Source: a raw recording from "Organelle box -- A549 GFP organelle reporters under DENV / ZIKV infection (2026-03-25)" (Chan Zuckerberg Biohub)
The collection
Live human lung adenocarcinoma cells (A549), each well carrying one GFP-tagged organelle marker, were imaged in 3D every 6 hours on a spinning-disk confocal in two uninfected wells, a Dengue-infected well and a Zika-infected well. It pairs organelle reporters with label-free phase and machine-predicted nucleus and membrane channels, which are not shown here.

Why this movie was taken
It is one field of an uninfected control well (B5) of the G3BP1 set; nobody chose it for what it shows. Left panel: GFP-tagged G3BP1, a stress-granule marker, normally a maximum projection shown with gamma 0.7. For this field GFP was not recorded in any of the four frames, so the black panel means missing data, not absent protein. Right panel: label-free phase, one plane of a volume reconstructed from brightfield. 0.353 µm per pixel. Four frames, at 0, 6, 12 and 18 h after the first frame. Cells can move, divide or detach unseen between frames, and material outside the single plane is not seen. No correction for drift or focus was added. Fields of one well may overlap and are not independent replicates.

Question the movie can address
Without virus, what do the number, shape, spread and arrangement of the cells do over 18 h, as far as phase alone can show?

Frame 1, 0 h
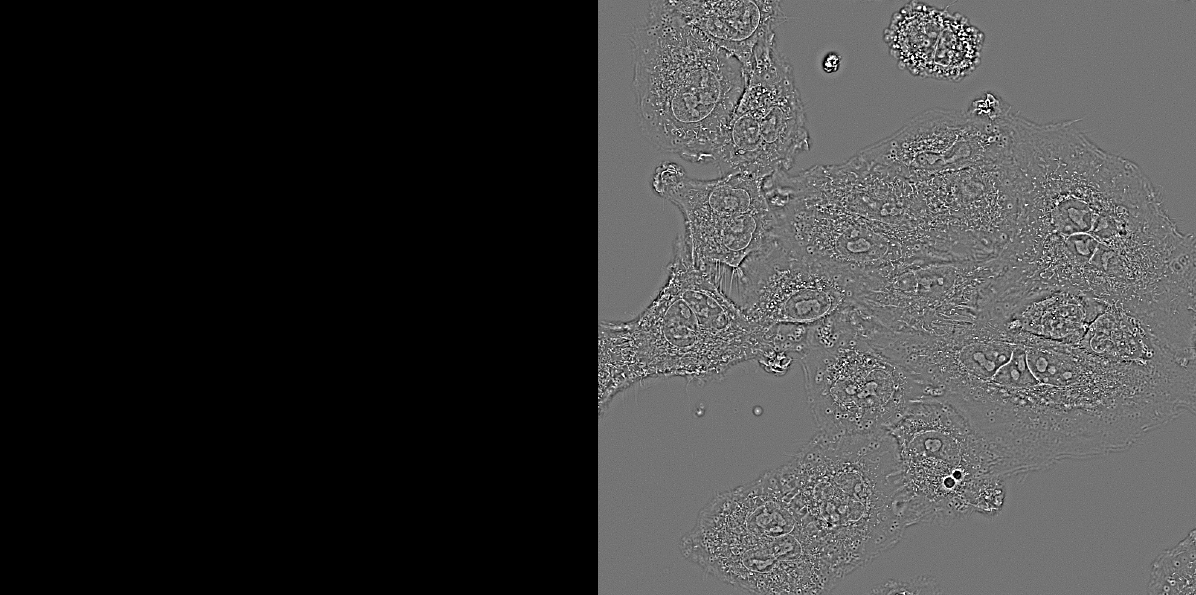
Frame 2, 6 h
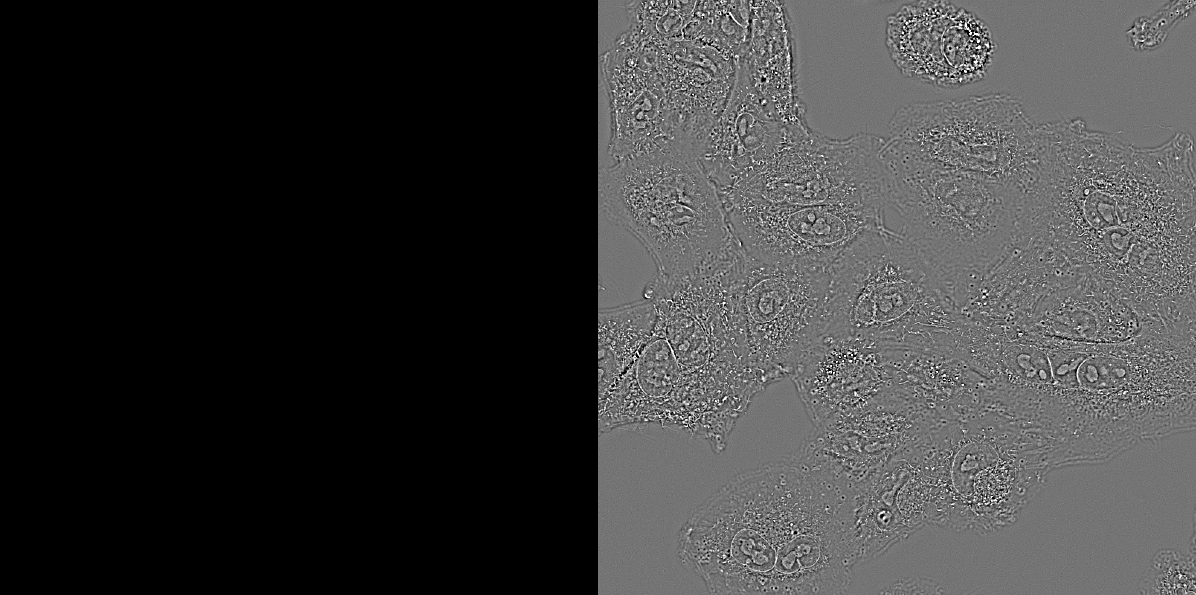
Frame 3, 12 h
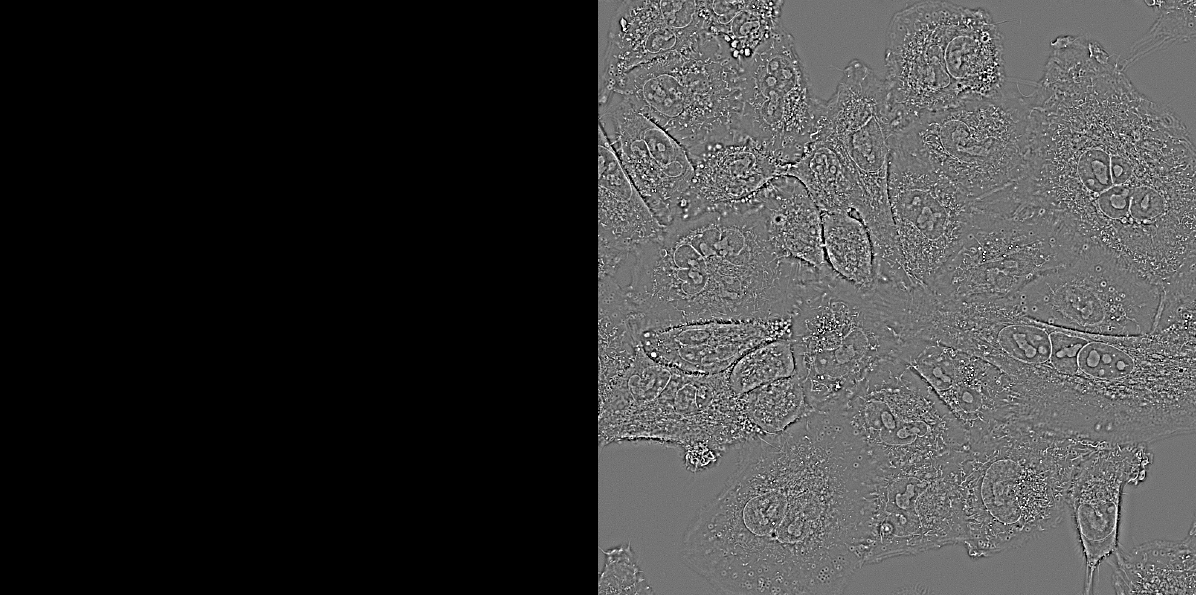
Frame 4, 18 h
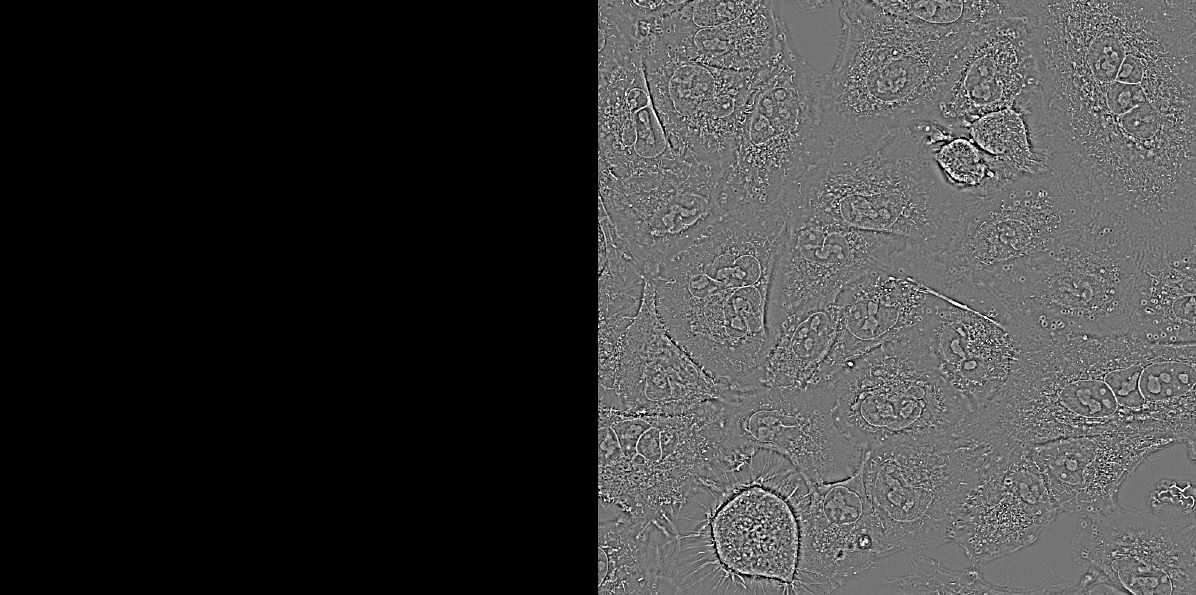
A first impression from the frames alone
A probable binucleate cell rounds up over a wide halo of retraction fibres, possibly entering mitosis. Seen: at 18 h a compact cell about 32 µm across, with no nuclear envelope or nucleoli in this plane, sits inside radiating fibres that cover much of the footprint of the earlier flat two-nucleus cell. The neighbour with a refractile inclusion still lies beside it. Established: cells entering mitosis round up by cortical actomyosin tension and stay tethered by retraction fibres; cells forced off the substrate in interphase can leave such fibres too. Inference: if this is the binucleate cell, its nuclei may be entering mitosis together with a doubled genome and perhaps extra centrosomes, so multipolar division is possible. It also sets a control baseline, because rounding like this could be misread as a viral effect.

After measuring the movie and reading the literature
Flat cell with two nuclei pulls in
In an uninfected dish, one large compact cell ringed by thin tethers appears where a wide, flat cell with two nuclei lay six hours earlier, but one image plane cannot show whether it is about to divide or has only pulled in its edges.

The deciding tests come first: chromosome state in other planes, the predicted-nucleus channel, and any later frame cannot be examined in this file. Whether this cell (n = 1, one frame) was dividing therefore stays open.

Seen. At 0, 6 and 12 h a broad, thin cell with two touching nuclei lies at the lower left. At 18 h that place holds a compact, teardrop-like cell of about 800 µm², 32 µm across, inside dense radial fibres. No nuclear envelope, nucleolus or chromosome plate is visible. The body lies wholly inside the 12 h footprint and 83% of the halo does too, 66-94% when the outlines or position are varied. The halo also extends past the old left edge, and drift could not be measured.

Inferred. It is probably the same cell, about 80%. Mitosis and interphase contraction are about equally likely, 45% each, with early death at 10%.

Several measurements speak against a confident call of mitosis. The cell is 2.2-3.0 times the area of four near-spherical cells without a visible envelope in three other movies. Doubled volume would give 1.6 times if both were spheres, so this cell is not fully rounded, is more than doubled in volume, or both. Absence of the nucleus in one plane is weak: one round cell in the same well stayed compact over 12 h and showed a nuclear outline in two frames but not the third. In another uninfected field, a contracted cell with fibres plainly keeps an interphase nucleus with nucleoli. Interphase cells losing adhesion are known to leave retraction fibres (PMC10165398).

Repeats. Compact cells with fibres all round and no visible envelope were found in 2 of 5 other movies: three cells, all in virus-treated wells. None was found in the three other uninfected movies. Looser forms, by eye, were in all five. These counts are too small to compare conditions. This one uninfected cell shows only that the shape can occur without virus.

The single excerpted plane could have hidden the nucleus and the 6 h sampling could have hidden an exchange of cells. Neither would create the sharp body or fibres; no projection or averaging is involved in the phase panel.

Synchronous entry of both nuclei and multipolar division are untested. They would be expected of a binucleate cancer cell: 86-91% of induced binucleate cells of three lines entered mitosis, in bipolar or multipolar form (PMC3208627; also PMC5355243). No paper accompanies the record. What is left as new is at most one untreated A549 example, unproven.

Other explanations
Interphase contraction or partial detachment, about 45%. For: in uninfected1_5 at 18 h, 1 of 1 contracted cell examined has fibres on several sides and a visible interphase nucleus with nucleoli; angular contracted cells without a visible envelope occur in uninfected2_7 at 6 h and ZIKV_2 at 0 h; de-adhering interphase cells leave retraction fibres (PMC10165398). Against: the halo here is fuller, and no nucleus is seen. Early death or detachment, about 10%. For: no later frame excludes it. Against: no blebs, fragments or strongly refractile contents. Another cell moved in, about 20%, a separate question of identity. For: 6 h gap, unmeasured drift, halo beyond the old left edge. Against: 83% overlap and the size. Focus or display artefact: the single excerpted plane may hide the nucleus; it does not explain the sharp body and fibres.

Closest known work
PMC3208627 (opened at passages), nearest: live imaging of cytochalasin-B-induced binucleate cells; 91% of HCT116, 89% of H1299 and 86% of HeLa binucleate cells entered mitosis, dividing in bipolar or multipolar ways. Same: binucleate cancer cells and mitotic entry; differs: induced, chromatin-labelled, followed through division; no A549 in the passages read. PMC5355243 (opened at passages): binucleate bronchial and mesothelial cells followed into bipolar or multipolar mitosis; differs in cell type and in asbestos or cyto-B treatment. PMC11287020 (opened at passages): fates of binucleate cells across cancer lines; looking for A549 returned no passage. PMC10165398 (opened at passages): retraction fibres in both mitotic and detachment-induced interphase rounding; tips stay in mitosis and slip after Accutase; HeLa, enzymatic detachment. PMC9106588, PMC7521479, PMC4910015 (not opened, abstracts only): mitotic rounding and retraction fibres. Left as new: at most one untreated A549 example, with mitosis unproven.

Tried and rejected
Drift correction for 12-18 h: whole-field and nine sub-block estimates disagreed, so none was used. A texture threshold could not outline cells at 18 h because too little empty background remained. Smoothed and local-SD views showed no hidden nucleus or plate. The first radial edge fits of comparison cells were irregular (min/max radius down to 0.44) and were replaced by closed contours; the contour on uninfected1_5 missed its cell, as the picture shows, and is excluded. The grid placement test shows only that the overlap is local, not which neighbouring cell it is. Halo position as a test of fibre tips staying or slipping was not decisive over 6 h. My earlier wording that such cells appear in every other movie was too wide and is narrowed to 2 of 5 like for like. GFP was not recorded.

